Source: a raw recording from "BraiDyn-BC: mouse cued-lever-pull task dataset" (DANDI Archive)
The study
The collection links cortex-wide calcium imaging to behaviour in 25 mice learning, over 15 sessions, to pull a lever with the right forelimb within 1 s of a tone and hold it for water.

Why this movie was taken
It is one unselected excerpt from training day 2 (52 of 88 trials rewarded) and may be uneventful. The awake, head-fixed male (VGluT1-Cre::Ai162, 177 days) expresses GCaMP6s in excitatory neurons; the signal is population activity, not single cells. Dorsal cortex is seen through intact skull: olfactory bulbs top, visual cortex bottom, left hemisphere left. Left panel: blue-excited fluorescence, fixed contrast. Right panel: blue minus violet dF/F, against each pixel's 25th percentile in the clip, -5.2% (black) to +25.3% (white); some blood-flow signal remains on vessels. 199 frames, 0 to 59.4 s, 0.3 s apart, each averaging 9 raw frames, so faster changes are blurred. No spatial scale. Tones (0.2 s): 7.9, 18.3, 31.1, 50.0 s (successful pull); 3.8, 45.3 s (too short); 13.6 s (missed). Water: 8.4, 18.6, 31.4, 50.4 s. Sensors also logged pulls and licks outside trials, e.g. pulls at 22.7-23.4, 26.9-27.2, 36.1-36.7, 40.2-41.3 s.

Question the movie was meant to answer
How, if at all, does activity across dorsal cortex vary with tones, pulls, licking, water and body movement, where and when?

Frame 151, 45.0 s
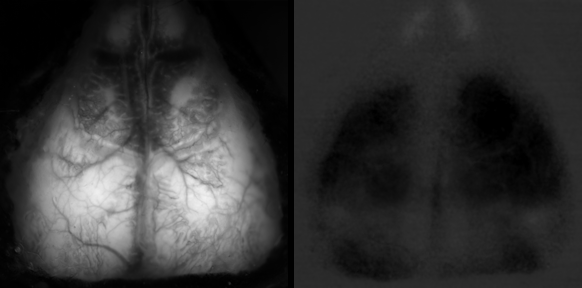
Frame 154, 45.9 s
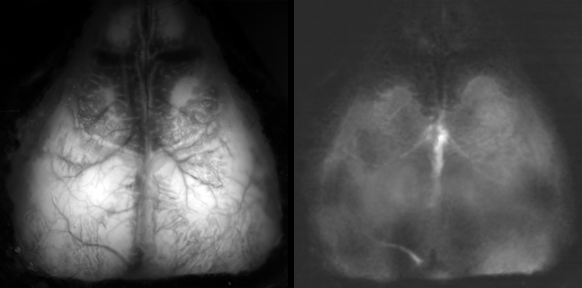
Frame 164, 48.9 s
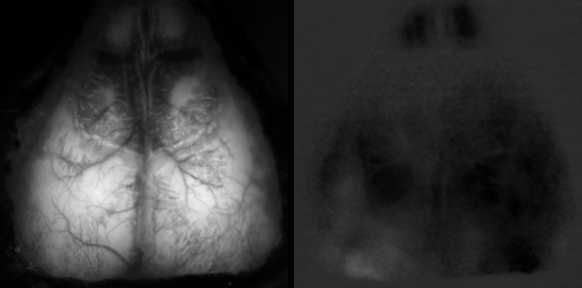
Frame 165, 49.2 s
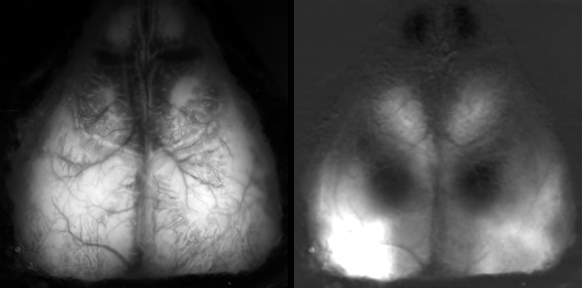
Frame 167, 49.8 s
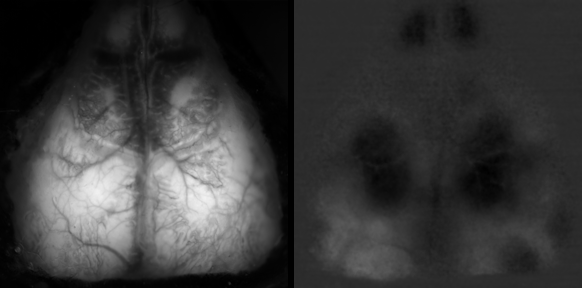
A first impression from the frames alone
A near-still mouse fires the clip's strongest local burst, lateralised to left visual cortex, and it is over within 0.6 s. Seen: from a weak left posterior patch at 48.9 s, left visual cortex exceeds the top of the dF/F scale at 49.2 s. The right side rises clearly less, frontal cortex rises on both sides, and only a weak residue is left at 49.8 s. The sensors logged no lick or pull, body movement was about a fifth of the session mean, and the sinus and left posterior vein stayed darker than cortex. Known: GCaMP6s decays slowly, so a fall this fast implies an abrupt stop in firing, perhaps hastened by blood absorption. Inference: an eye movement or right-field visual input, a spontaneous synchronous discharge (reported in some other GCaMP6 lines), or an unlogged twitch. One event just before the 50.0 s tone cannot show anticipation.

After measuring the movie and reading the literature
A brief, left-leaning flash in visual cortex
While the sensors logged no pull or lick, this mouse's visual cortex on both sides, more strongly on the left, flashed with activity for about half a second together with medial frontal cortex; five of the six such large, fast flashes found in two recordings of this mouse fell at a lever pull and this was the one that did not, so a small unrecorded movement is the likeliest but untested cause.

The deciding tests (eye, face and paw video, raw 30 Hz frames, field potential) could not be run, so the cause of this event is untested. The event itself is real. At 49.2 s, with no pull or lick logged and movement at 0.2 of the session mean, left visual cortex rose in one 0.3 s frame from 0.9 to 27.9% and the right from -3.0 to 18.0%; medial frontal and lateral cortex rose about 10-13% and limb somatosensory cortex 4-6%. Two frames later the left was at 2.9%. The rise is bilateral with a left weighting, and about 40% of the final left-right gap was there a frame earlier.

Processing did not make it. Violet, where it can be derived, stayed within about 1%; the image did not move; a percentile baseline cannot create a one-frame patterned rise. Nine-frame averaging does hide the true rise and width, and makes any burst shorter than 0.3 s look like a single frame. The 60 s excerpt means 'strongest' is a statement about this clip only.

It is not unique. Taking large (15% or more) and fast (0.8 s or less) posterior events, there are 3 in this clip and 3 in the same mouse at rest 17 days later, none in the same mouse under anaesthesia and none in 3 other mice. One, at 22.8 s, leans right. Five of the 6 fall at a lever pull (p=0.005), and 9 of 11 with a looser width (p=0.0009); the 49.2 s event is the exception. I therefore favour a small movement the sensors missed, of eye, face or paw, with a purely spontaneous burst next.

Several measurements go against this. The event has no logged movement. The pull test was chosen after looking, is not significant in the task clip alone (2 of 3, p=0.13), and vanishes with a looser amplitude cut. The occipital-frontal map is common: it matches (r>0.6) 27% of rising frames here and reaches 0.90 in one slow event under anaesthesia, while two sharp resting events do not match. Map likeness is therefore weak evidence of kinship.

The first reader's argument that firing must stop abruptly is not needed; a short burst with a 0.3 s decay constant suffices, although that constant was chosen to fit.

The nearest known paper is Steinmetz 2017 (PMC5604087): epileptiform events, also abrupt and large, but anterolateral, symmetric and more frequent. The authors state their mice lack these. What is left as new is small: a posterior-weighted, side-varying pattern in one mouse. Head-fixed mice make about three saccades a minute and these drive V1, so eye video comes first. One event cannot show anticipation.

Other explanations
1. Interictal-like discharge of a GCaMP6 line, about 12%. For: abrupt, large, recurring in one mouse, absent from 3 other mice; a discharge could itself twitch the limb, so pull coupling does not exclude it. Against: known events are largest anterolaterally, usually weak or absent in visual cortex, nearly always symmetric and at >0.1 Hz; here posterior-weighted, side varies, 3 strict events per minute (0.05 Hz) in each clip. The authors report none.
2. Right-field visual input alone, about 6%. For: left-weighted, no motor event logged. Against: strong right response plus frontal and lateral parts; no stimulus logged. Room light and eye position unknown.
3. Anticipation of the 50.0 s tone, about 4%. Against: counterparts occur at rest without tones; no such event precedes the other 6 tones in the traces.
4. Haemodynamic, motion or light artefact, about 3%. Against: violet flat where measurable, no shift, patterned map with limb cortex spared, olfactory bulb not rising. A violet check of the saturated core was not possible.

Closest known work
Nearest: PMC5604087 (opened; Steinmetz 2017), brief, large epileptiform widefield events in some GCaMP6 lines. Same: abrupt, >10% dF/F, recurring. Differs: anterolateral, usually weak in visual cortex, nearly symmetric, mainly Emx1-Cre;Ai93; Ai162 not in the passages read. Left as new: only the posterior-weighted, side-varying pattern in one Ai162 mouse, cause untested.
PMC6510533 (opened; Shimaoka 2019): ongoing activity without movement is largely bilateral, less so in monocular V1 and, during task, M2. Differs: ordinary fluctuations, not sharp events.
PMC9534749 (opened; Miura & Scanziani 2022): saccades drive V1 in head-fixed mice, about 3 per minute. Differs: V1 electrophysiology, not cortex-wide.
PMC10506534 (opened; 2023): saccade-responsive cells in all visual areas, higher proportions in TIGRE 2.0 (Ai148/Ai162) reporters. Differs: single cells.
PMC5550430 (opened; Rossi 2017): drug-induced V1 interictal events, brief and local. Differs: induced focus, smaller region.
PMC9631115 (opened; Peters 2022): visual responses in medial frontal cortex after learning. Differs: stimulus-evoked.
PMC6086366 (tried for Daigle 2018; not in the open collection, identity recalled from memory).

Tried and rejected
- Light leak, motion, blood flow, display saturation as causes.
- Uniqueness: rejected; 5 further strict events in the same mouse.
- Left-specificity: rejected as a rule; 22.8 s leans right, rises at 49.2 s are 27 against 21 points.
- Map similarity as proof of a family: rejected, too common among rising frames and seen under anaesthesia.
- No pull coupling (my first reading): replaced. It holds only for the looser event set; large brief events are coupled.
- Rest 11.7 and 46.2 s as counterparts: rejected on maps.
- Anaesthetised left-eye flash to locate V1: single-trial response weak in large slow waves, only a rough guide.
- Literature searches for cortex-wide saccade or occipital-frontal flashes in mice: no direct match.

